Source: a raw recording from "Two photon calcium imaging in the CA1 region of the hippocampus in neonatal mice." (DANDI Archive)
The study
The authors image hippocampal area CA1 with a two-photon microscope in unanaesthetised, head-fixed mouse pups 5 to 12 days old, in most sessions recording spontaneous movements at the same time. They ask how the activity of pyramidal cells and inhibitory interneurons relates to the pup's own movements, and whether that changes with age.

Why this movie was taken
It is one excerpt of one recording from that collection, not chosen for what it shows, so it may be uneventful. Wild-type (SWISS) pup, postnatal day 7, spontaneous activity, no stimulus; CA1 pyramidal cell layer. GCaMP6s, from a virus injected at birth, is expressed in both pyramidal cells and interneurons, and nothing in the picture tells them apart. One grey panel; brightening reports calcium rises in active neurons. Twitches were recorded at 7.9 and 41.8 s. The clip runs 0 to 59.48 s in 170 frames, about 0.35 s apart, each an average of 3 raw frames (about 8.5 Hz), so faster changes are blurred. Pixels are nominally 1 µm after 2x enlargement. Motion-corrected by the authors, edges trimmed, lightly smoothed, fixed contrast, gamma 0.8; bleaching not corrected. Body movements can shift the focal plane, and the picture may be rotated or mirrored.

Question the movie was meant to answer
Where and when does fluorescence change in the CA1 field, in single cells or in many together, and do any changes bear a relation in time to the recorded twitches?

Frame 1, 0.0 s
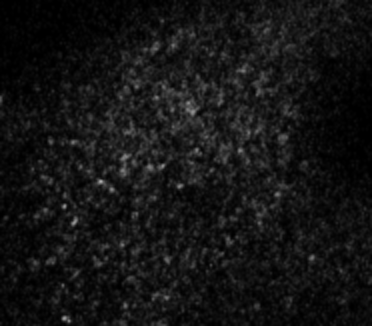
The CA1 pyramidal layer of this seven-day-old pup is a dense sheet of young excitatory neurons with scattered GABAergic interneurons, still being wired together. In each GCaMP6s-expressing cell, spikes open voltage-gated calcium channels, and the indicator reports the resulting calcium rise within a few hundred milliseconds, then fades over a second or more, so brief bursts appear as longer glows. Other work in newborn rats shows that twitches are followed by hippocampal early sharp waves, presumably because sensory feedback reaches CA1 through the entorhinal cortex (PMC10217913, PMC11082381); entorhinal, CA3 and local inputs can also recruit cells without movement. The recording asks which pattern occurs here, with twitches logged at 7.9 and 41.8 s.

At the start, the network appears mostly quiet. Neurons and neuropil give a weak, grainy signal across a broad central band, with no large group of somata lit together. The fainter flanks probably reflect tissue curving out of focus or uneven expression. A few small bright spots, some elongated, stand out; they could be parts of active cells, processes, or structures with high resting fluorescence. One frame cannot separate these, nor tell pyramidal cells from interneurons, so this is the baseline against which later rises can be judged.

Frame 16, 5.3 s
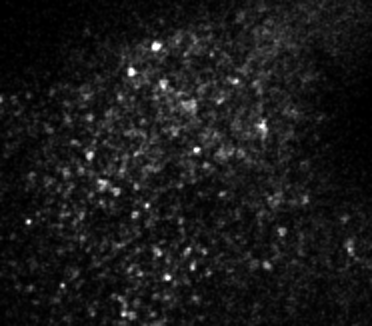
The CA1 network has left its quiet state and is recruiting neurons in successive groups that build steadily, all before the first logged twitch at 7.9 s. About a dozen scattered cells are bright by 1.8 s; individual cells fade over the next second or two, as expected for GCaMP6s after a short burst, but others replace them faster than they are lost. By 3.5 s nearly 30 are lit, including a tight group at one edge of the field that stays bright at 4.2 s. By 5.3 s about 45 cells are active across the layer, though most of their neighbours stay dim, and the diffuse glow between them is rising too, so neuropil activity is growing with the cells.

This dispersed co-activation probably reflects shared entorhinal, CA3 or local drive, since no logged twitch precedes it. An unlogged movement, or one before the clip began, cannot be excluded. Of the pair of spots visible since the start, one flares from 1.8 to 2.5 s and sinks back toward its first level, so it is probably a neuron that has high resting fluorescence and also fires.

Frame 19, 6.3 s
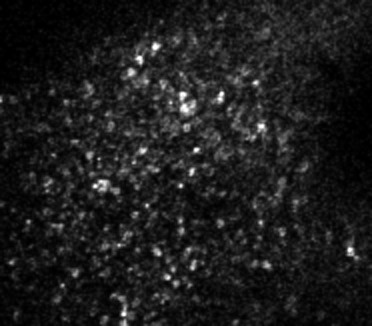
The CA1 network keeps recruiting cells in a staggered way, and the event grows to about 65 active cells by 6.3 s, more than half of them not active a second earlier. In the central group, one or two cells brighten by 5.6 s, and their neighbours join by 6.0 and 6.3 s. A cell between two already active ones lights by 6.0 s, and a separate pair follows at 6.3 s. Meanwhile several cells lit at 5.3 s dim, consistent with calcium clearance and slow GCaMP6s decay after firing stops. The glow between cells brightens as well, as expected if axons and dendrites of many neurons are active.

Because recruitment is spread over about a second, it looks less like one synchronous volley than continuing drive reaching different cells, probably from entorhinal, CA3 or local recurrent input. A few neighbours light together, which could mean shared input, but most new members are scattered and neuropil glow could exaggerate the coupling. Other cells stay bright in place throughout, which makes a large focal shift less likely. The first logged twitch is still 1.6 s away, so it cannot have triggered these rises.

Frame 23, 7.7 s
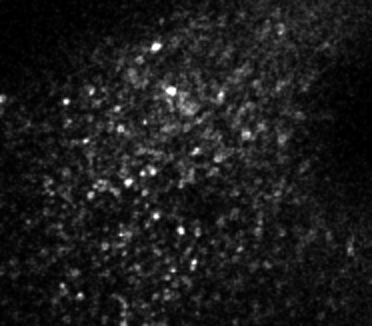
The CA1 network reaches a first broad peak and begins to fall from it, all before the twitch. Active cells hold at about 70 to 75 from 6.7 to 7.7 s, while the glow of the whole layer is greatest at 7.0 s and then declines. Within this plateau the membership turns over: between 6.7 and 7.0 s several dispersed cells brighten, including one beside the fading central group, a neighbouring pair and a ring-like cell near the layer's edge. A cell near that pair and another farther along the layer become bright by 7.4 s. Most cells active at 6.3 s are still lit at 7.7 s, and almost half of those lit at 7.7 s are new, while the central group fades gradually, as expected once firing stops and calcium is cleared.

Ongoing entorhinal, CA3 or local excitation probably sustains the plateau, perhaps with interneurons limiting how many cells join, though the movie cannot show inhibition. Other cells hold their positions, so a large focal shift is unlikely. The last frame's averaging window may reach the 7.9 s twitch, but these cells were already rising, so that twitch's feedback did not start them.

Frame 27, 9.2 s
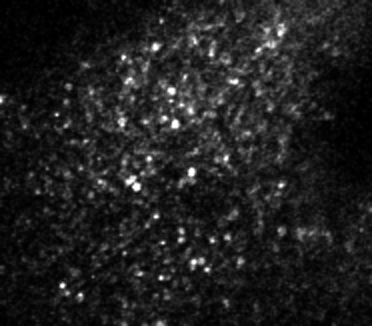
The CA1 network sinks briefly around the logged twitch and then enters its broadest and most abrupt recruitment so far. Active cells fall from about 73 at 7.7 s to 50 at 8.4 s as earlier firing ends, with few new starts; a ring-like cell near the layer's edge, already lit at 7.0 s, brightens strongly again by 8.1 s. A cell in the central group starts to rise at 8.4 s and is bright by 8.8 s, when a neighbour joins the cell that was already active beside the dim central gap. More than 50 cells start between 8.8 and 9.2 s, so that about 84 are active across the layer, including several beyond that gap.

The order fits sensory feedback from the twitch, relayed through cortex to hippocampus. The delay, about 0.9 s, is longer than the 0.2 s typical of evoked sharp waves in anaesthetised newborn rats (PMC10217913); indicator rise and frame averaging explain part of it, and local or CA3 excitation probably prolongs the response. The pre-twitch event was almost as broad but took several seconds to build, so one pairing could still be coincidence. Long-lasting bright cells keep their positions, arguing against a large focal shift.

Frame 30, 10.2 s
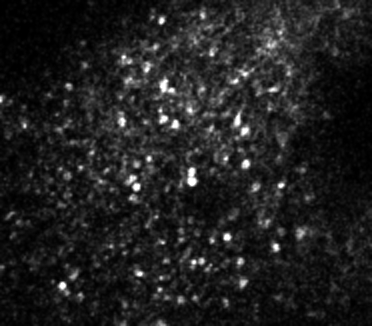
The CA1 network is still recruiting cells more than two seconds after the twitch, so the activity at 9.2 s was one stage of a longer sequence rather than its end. One cell in the sparse region beyond the dim gap brightens by 9.5 s. By 9.9 s, when the whole layer glows brightest, a larger dispersed set has joined, including three cells on the far side of the central group, one of which shows a tapering process. At 10.2 s a cell beside the gap becomes as bright as its neighbour, which had lit at about 9 s. Meanwhile several cells lit at 9.2 s dim, so membership turns over while the number active holds near 85.

The tapering process is probably a proximal dendrite filling with calcium, but it does not identify the cell type. A beaded oblique line running toward the layer's edge is clearest at the same time and may be a longer neurite, or a row of small bodies. Such late rises are hard to explain by direct feedback from one brief twitch. Entorhinal, CA3 or local excitation, or an unlogged movement, is likelier. Many bright cells hold position, arguing against a large focal shift, though a small one in depth could add to the near-simultaneous appearances at 9.9 s.

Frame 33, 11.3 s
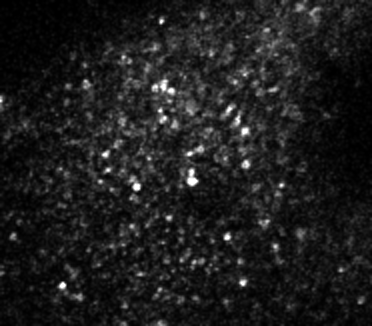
The CA1 network is just past the brightest point of its post-twitch recruitment, but nearly as many cells are active as before, because new members replace those that drop out. Of the cells active at 10.2 s about 70% are still lit a second later; those that fade include several beyond the dim gap and, partly, the cell with the tapering process. The overall glow falls by about a tenth, which fits calcium clearance and GCaMP6s decay as firing slows.

Some recruitment comes in small clusters: an elongated cell beside the tapering one appears by 10.6 s and strengthens by 10.9 s, when another lights next to the bright elongated body in the central group. By 11.3 s that body's other neighbour has brightened too, as have two adjoining cells near the bright pair beside the gap and a few cells farther along the layer. Local, entorhinal or CA3 input probably drives these late joiners, since they rise about three seconds after the twitch. Fading and rising cells lie close together while others stay bright in place, so a large focal shift explains this poorly.

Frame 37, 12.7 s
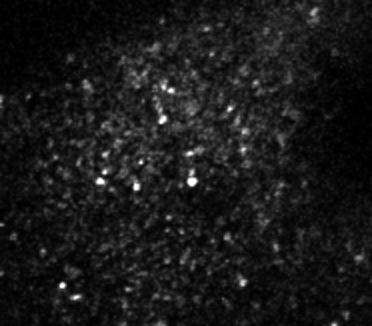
The CA1 network is now settling after its broad recruitment: losses outpace gains, and active cells fall from about 80 at 11.3 to 11.6 s to about 50 at 12.7 s. Over half of the cells active at 11.3 s fade, including one in the central trio, which dims to a faint ring (GCaMP6s is largely excluded from the nucleus), and the smaller partner of the bright cell beside the gap. That bright cell stays at its maximum. It was dark until about 9.5 s, so high resting fluorescence cannot explain its glow, and repeated firing or a very large calcium load is likelier.

Against this decline, a cell near the trio brightens sharply by 12.0 s and holds, while another, across the layer, jumps between 12.3 and 12.7 s. A small bright spot and an elongated cell farther off had already strengthened by 11.6 s. These scattered, unsynchronised rises, about four to five seconds after the twitch, probably reflect residual entorhinal, CA3 or local drive rather than direct sensory feedback. Fading neighbours stay in place, so calcium decay explains most losses better than a large focal shift.

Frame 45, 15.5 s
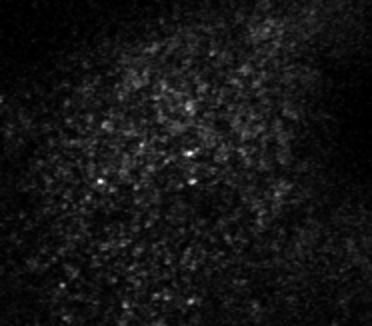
The CA1 network falls back toward its quiet state, with active cells dropping from about 50 at 12.7 s to about 20 at 14.4 s and only seven by 15.5 s. Most cells lit at 12.7 s fade gradually, including the central trio and the isolated cells on its far side, as expected when firing stops and calcium is cleared.

Several cells still rise against this decline, a few of them together at 13.7 s. One beside the trio starts by 13.0 s, peaks around 13.4 to 13.7 s and then fades to a dim body. Another, across the layer, starts at 13.0 s, is bright from 13.4 to 14.4 s and then fades. A third, between the trio and the dim gap, nearly disappears at 13.7 s but brightens again by 14.4 s and holds, so it was probably re-excited by residual entorhinal, CA3 or local input.

The bright cell beside the gap, at its maximum from 10.2 to about 14 s, now shrinks and dims, as expected when sustained firing ends. These late rises, at least five seconds after the twitch, show no clear relation to it.

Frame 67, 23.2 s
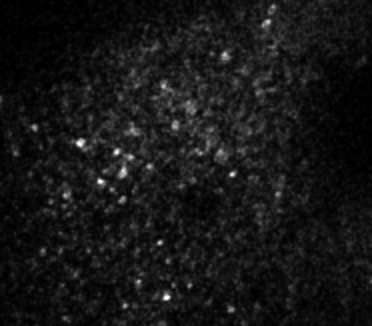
The CA1 network rests for several seconds, then recruits a small dispersed set of neurons with no logged twitch nearby. Most cells bright at 15.5 s lose their calcium signal by 16.9 s, and the layer stays near baseline at 17.9 s, with two to four spots lit. One of the bright cells near the dim gap glows weakly again at 19.4 s. A cell at the layer's far edge, faint at 19.4 s, rises through 20.8 s and is bright at 21.8 s, when a single cell nearer the centre joins it.

Between 21.8 and 23.2 s about 20 more cells light up over more than a second, with a loose cluster in the central group, while those two early risers are already dimming. One cluster member was bright at 15.5 s and reactivates in the same place, which argues against a large focal shift; the bright cell beside the gap does not rejoin.

This event comes 14 s after one twitch and over 18 s before the next, so entorhinal, CA3 or local recurrent excitation probably drives it, unless a movement went unlogged. It shows that CA1 can be recruited without a twitch, but it is only about a quarter as large as the 9.2 s event and slower to build, so it weakens that pairing little.

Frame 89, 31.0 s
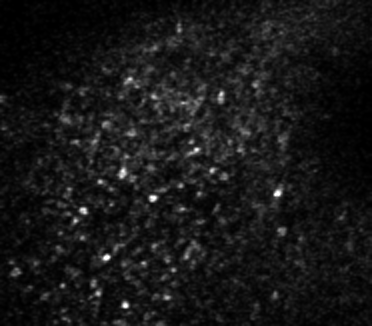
The CA1 network goes through another full cycle, falling quiet after the 23.2 s event and then recruiting a second, larger set, again with no logged twitch nearby. Most of the earlier cells fade by 25.7 s. One central cell joins late, flaring between 23.6 and 23.9 s and fading from 24.6 s. Another, far along the layer, dims slightly, brightens again at 25.0 to 26.0 s and is still visible at 28.5 s, so it fired again after the event rather than decaying from one burst.

A few isolated cells light from 25.7 to 28.5 s before many dispersed cells join, about 26 active at 29.2 s and 45 by 29.9 s. These include the elongated central body active at 23.2 s and a curved profile, probably adjoining cells or processes. By 31.0 s several different cells are bright while that body dims but persists, so recruitment again turns over rather than ending in one volley.

This event precedes the next twitch by over 10 s, favouring entorhinal, CA3 or local recurrent drive, unless a movement went unlogged. Reactivation in place argues against a large focal shift, but the added texture at 31.0 s could be neuropil activity or a small shift.

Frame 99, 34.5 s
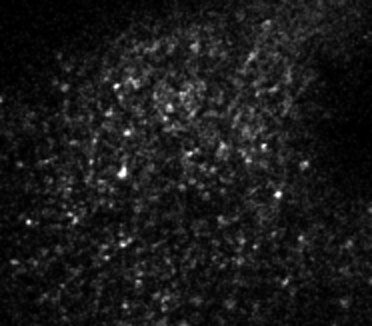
The CA1 network winds down from the 31.0 s event, then recruits another dispersed set, again without a logged twitch. Most active cells fade by 33.4 s, as expected when firing stops and GCaMP6s releases calcium, and by 33.8 s fewer than 20 remain lit. Not all decline together: a ring-like cell flares at 31.3 to 31.7 s where a cell also fired at 13.4 and 23.9 s, and a few others stay bright until 33.4 s. One central cell then fires almost alone at 33.4 s, next to the one lit at 31.0 s, so that elongated profile is probably two adjoining cells.

Between 33.8 and 34.5 s about 30 cells brighten across the layer, including a teardrop-shaped one active at 31.0 s. This onset is brisk but not exceptional: it resembles the start near 29.2 s and is slower than the surge after the first twitch. Entorhinal, CA3 or local input probably drives it, over 7 s before the next twitch. One bright cell beyond the central group holds its place throughout, arguing against a large focal shift, but the sharper background texture at 34.5 s leaves a small shift or an unlogged movement possible.

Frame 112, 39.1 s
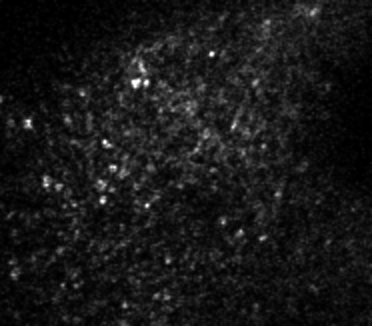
The CA1 network completes another cycle, and the event that began at 34.1 s keeps growing to become one of the broadest of the clip, with about 70 cells active at 35.5 s and no twitch logged near it. One central cell is bright by 35.2 s and its neighbour by 35.5 s, while the teardrop-shaped cell stays lit until 36.6 s. The diffuse glow rises and falls with the cells. Most of this set then fades by 37.7 s, as expected when firing stops and GCaMP6s releases calcium. One cell near the teardrop brightens only as the others decline and still glows at 39.1 s, so it was probably recruited separately.

The layer is much quieter at 38.4 s, apart from this cell, a faint pair, one far-edge cell and other weak spots. By 39.1 s that pair is bright, with an oblique streak above it, perhaps a dendrite, and several cells to one side of the central group have joined. One pair member lies where a cell was active at 35.2 s, arguing against a large focal shift.

This new, smaller event starts about 3 s before the 41.8 s twitch, so entorhinal, CA3 or local drive is likelier than its feedback, barring an unlogged movement.

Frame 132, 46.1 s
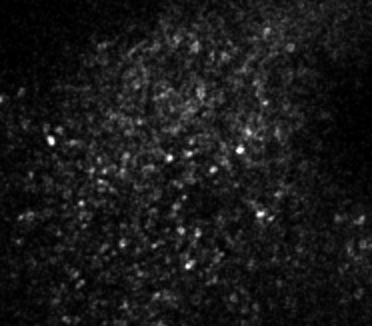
The CA1 network completes another quiet-to-active cycle after the second logged twitch (41.8 s), then starts a second build-up. By 39.4 s a cell beside the lower cluster is very bright, and by 40.1 s one member of the bright pair fades; most of the set fades by 41.5 s and the layer is nearly quiet at 42.6 s, 0.8 s after the twitch.

New cells start at 42.9 s, and by 43.6 s about two dozen are active, including a far-edge cell with a tapering process, probably a dendrite, and an immediate neighbour of the cell that had just dimmed. Recruitment then turns over: the far-edge cell fades by 45.0 s while a cell across the layer intensifies. After a shallow dip at 45.4 s, activity climbs again, and by 46.1 s most active cells are new, some on the formerly dark flank.

The delay, about 1.1 s, resembles the 0.9 s after the first twitch, consistent with sensory feedback. However, this response is small, and the three events before it, without twitches, began about 4.5 to 5 s apart. This one comes only slightly ahead of that schedule, so ongoing entorhinal, CA3 or local drive could explain it too.

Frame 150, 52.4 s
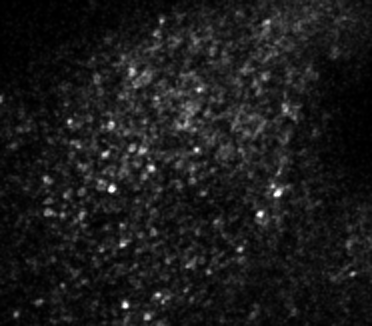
The CA1 network carries its renewed build-up to a peak, falls quiet, then recruits another broad set with no logged twitch nearby. About 40 cells are active from 46.5 to 47.5 s, more than in the first seconds after the twitch. A tight trio starts at 46.5 s and is bright by 47.2 s, with a cell near the layer's edge and several dispersed cells, as some of those lit at 46.1 s dim. Most then fade by 49.3 s, and the layer is nearly quiet at 50.3 s. One central cell, lit by 47.5 s, stays near its maximum through 50.3 s and is still visible at 52.4 s. That outlasts one brief burst, so it probably kept firing.

By 51.4 s a small local group to one side of this cell lights, with a few distant cells. By 52.4 s recruitment spreads across the layer, to about 50 active cells, including a far-edge cell with an adjoining streak, perhaps a dendrite. A cell bright at 46.1 s reactivates in place, arguing against a large focal shift.

The new rise comes about 9 s or more after the twitch, so it favours entorhinal, CA3 or local recurrent drive, barring an unlogged movement. Without a quiet gap before 47.2 s, the 4.5 to 5 s rhythm I noted looks less regular.

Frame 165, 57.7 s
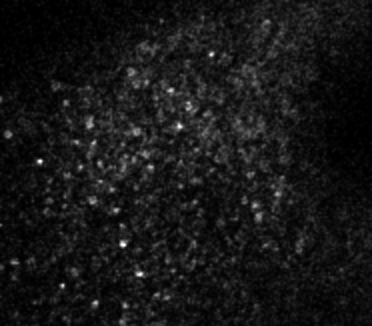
The CA1 network holds its 52.4 s event at a plateau of about 50 cells until 53.8 s, then winds down slowly and without a fully quiet gap. By 53.5 s a cell in the upper central layer brightens strongly, in the place where a cell fired at 13.4 and 35.2 s. By 54.2 s a cell near the layer's edge has intensified, and a third cell has joined the active pair near the far edge. Most of this set dims between 54.9 and 57.0 s. The strong central cell fades slowly into a faint ring by 57.7 s, as expected if a large calcium load clears from cytoplasm around a nucleus that largely excludes GCaMP6s; continued firing could have prolonged its glow.

Meanwhile, a few new cells start in most frames from 55.3 to 57.4 s, so nearly 40 are still active at 56.3 s and about 30 at 57.7 s, most of them not part of the 53.8 s set. Nearly 12 to 16 s after the last logged twitch, these rises favour entorhinal, CA3 or local drive, barring an unlogged movement. Fading cells hold their positions, arguing against a large focal shift. No new broad volley has arisen since 51.4 to 52.4 s, further weakening the 4.5 to 5 s rhythm.

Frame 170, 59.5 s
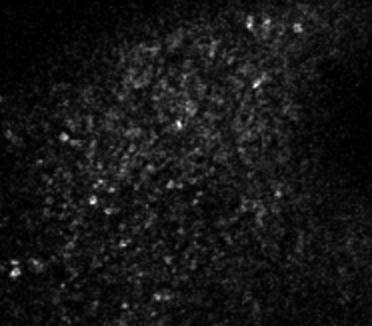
The CA1 network thins out as the clip ends, from about 30 active cells at 57.7 s to about 20, while new recruitment begins in a few mostly local places. A dim ring-like cell brightens sharply by 58.1 s. An elongated neighbouring profile joins by 58.4 s, and small bodies nearby strengthen by 58.8 s. They may share input, but across the clip close neighbours did not start together more often than scattered cells did, so chance can explain one such group. A pair at the layer's edge also builds up. At the far side, an oblique profile, perhaps a dendrite or elongated soma, and one cell appear by 58.8 s, followed by two more cells at 59.1 s. Meanwhile most cells lit at 57.7 s fade, and the first cell is dimming again by 59.5 s, consistent with calcium clearance.

These staggered rises, over 16 s after the last logged twitch, favour entorhinal, CA3 or local drive, barring an unlogged movement. Whether they grow into a broad event is unknown. Across the clip, recruitment followed both twitches after about a second, but comparable events arose without any, so two twitches alone cannot establish a causal link.

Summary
CA1 neurons fire when excitatory input, probably from entorhinal cortex, CA3 or local partners, outweighs inhibition. Spikes let calcium in, and GCaMP6s reports the rise with a glow that fades over a second or more. This network alternated between near-silence and sparse recruitment of dispersed cells, with the neuropil glow rising and falling alongside. After a quiet start, activity built from 1.4 s to a broad peak of about 70 to 75 cells at 6.7 to 7.7 s, before any logged twitch. It dipped to about 50 cells around the 7.9 s twitch, then surged abruptly at 8.8 to 9.2 s to the broadest event (about 85 to 90 cells until 10.6 s), ran down to a few cells by 15.5 s and was near baseline by 17.9 s. Further events peaked near 22.9 s (about 23 cells), 30.3 s (47), 35.5 s (70) and 39.1 s (33) without a logged twitch just before them. After the 41.8 s twitch a small event peaked at 44.0 s (25), a second build-up at 46.5 to 47.5 s (42), and another event at 52.8 s (55). Mostly local recruitment was under way when the clip ended at 59.5 s. Even the largest event lit about a fifth of the cells that were ever active at one time, and membership changed within and between events.

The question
The movie answers partly. It shows where and when clearly: changes occur in single cells, small neighbouring groups and dispersed sets across the layer. Bright cells kept their positions and no lateral shift was found, so lateral drift does not explain them; small shifts in depth may contribute. The relation to twitches is suggestive. New starts were few just after each twitch and then rose about 0.9 s after the first (8.8 s) and 1.1 s after the second (42.9 s). Yet the events at 7, 30.3, 35.5 and 52.8 s were larger than the one after the second twitch and had no preceding logged twitch nearby. Twitches are therefore not necessary, and two cannot establish that they trigger activity. Another minute from the same pup strengthens the case: starts rose 0.7 to 1.1 s after each of its five logged twitches, and shifting the twitch times at random rarely reproduced the combined match (about 1 in 100 or fewer). That minute also held a broad event at 42 to 45 s with no logged movement near its start, and one other seven-day-old pup tested showed no such alignment. Unlogged movements remain possible.

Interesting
1. Recruitment often spread over a second or more, with new cells rising as others faded. This could mean that activity propagates through immature recurrent circuits, or that continuing entorhinal input reaches different cells. I am confident of the turnover, but not of the mechanism. Faster imaging with spike inference, repeated across many events, could test for a reproducible order; silencing CA3 or entorhinal input could test the source.

2. The delay after twitches, about a second, is longer than the 0.2 s typical of sharp waves evoked by somatosensory stimulation in anaesthetised newborn rats (PMC10217913). Slow indicator rise and frame averaging explain part; a multi-step relay or an offset in the movement record could explain the rest. Confidence is moderate for the delay and low for its cause. Simultaneous field potential recording with muscle activity would test it. Close neighbours, by contrast, did not start together more than expected by chance.

3. A few cells outlasted their event or fired again after it (one dimmed and re-brightened at 25.0 s, and was visible to 28.5 s; another glowed from 47.5 to 52.4 s), suggesting sustained firing, possibly in interneurons or highly connected cells. I am moderately confident of this, but slow calcium clearance could explain some of the glow, and cell identity is unknown. Targeted recording with an interneuron marker would separate these possibilities; stimulating single such cells would test their influence on the network.

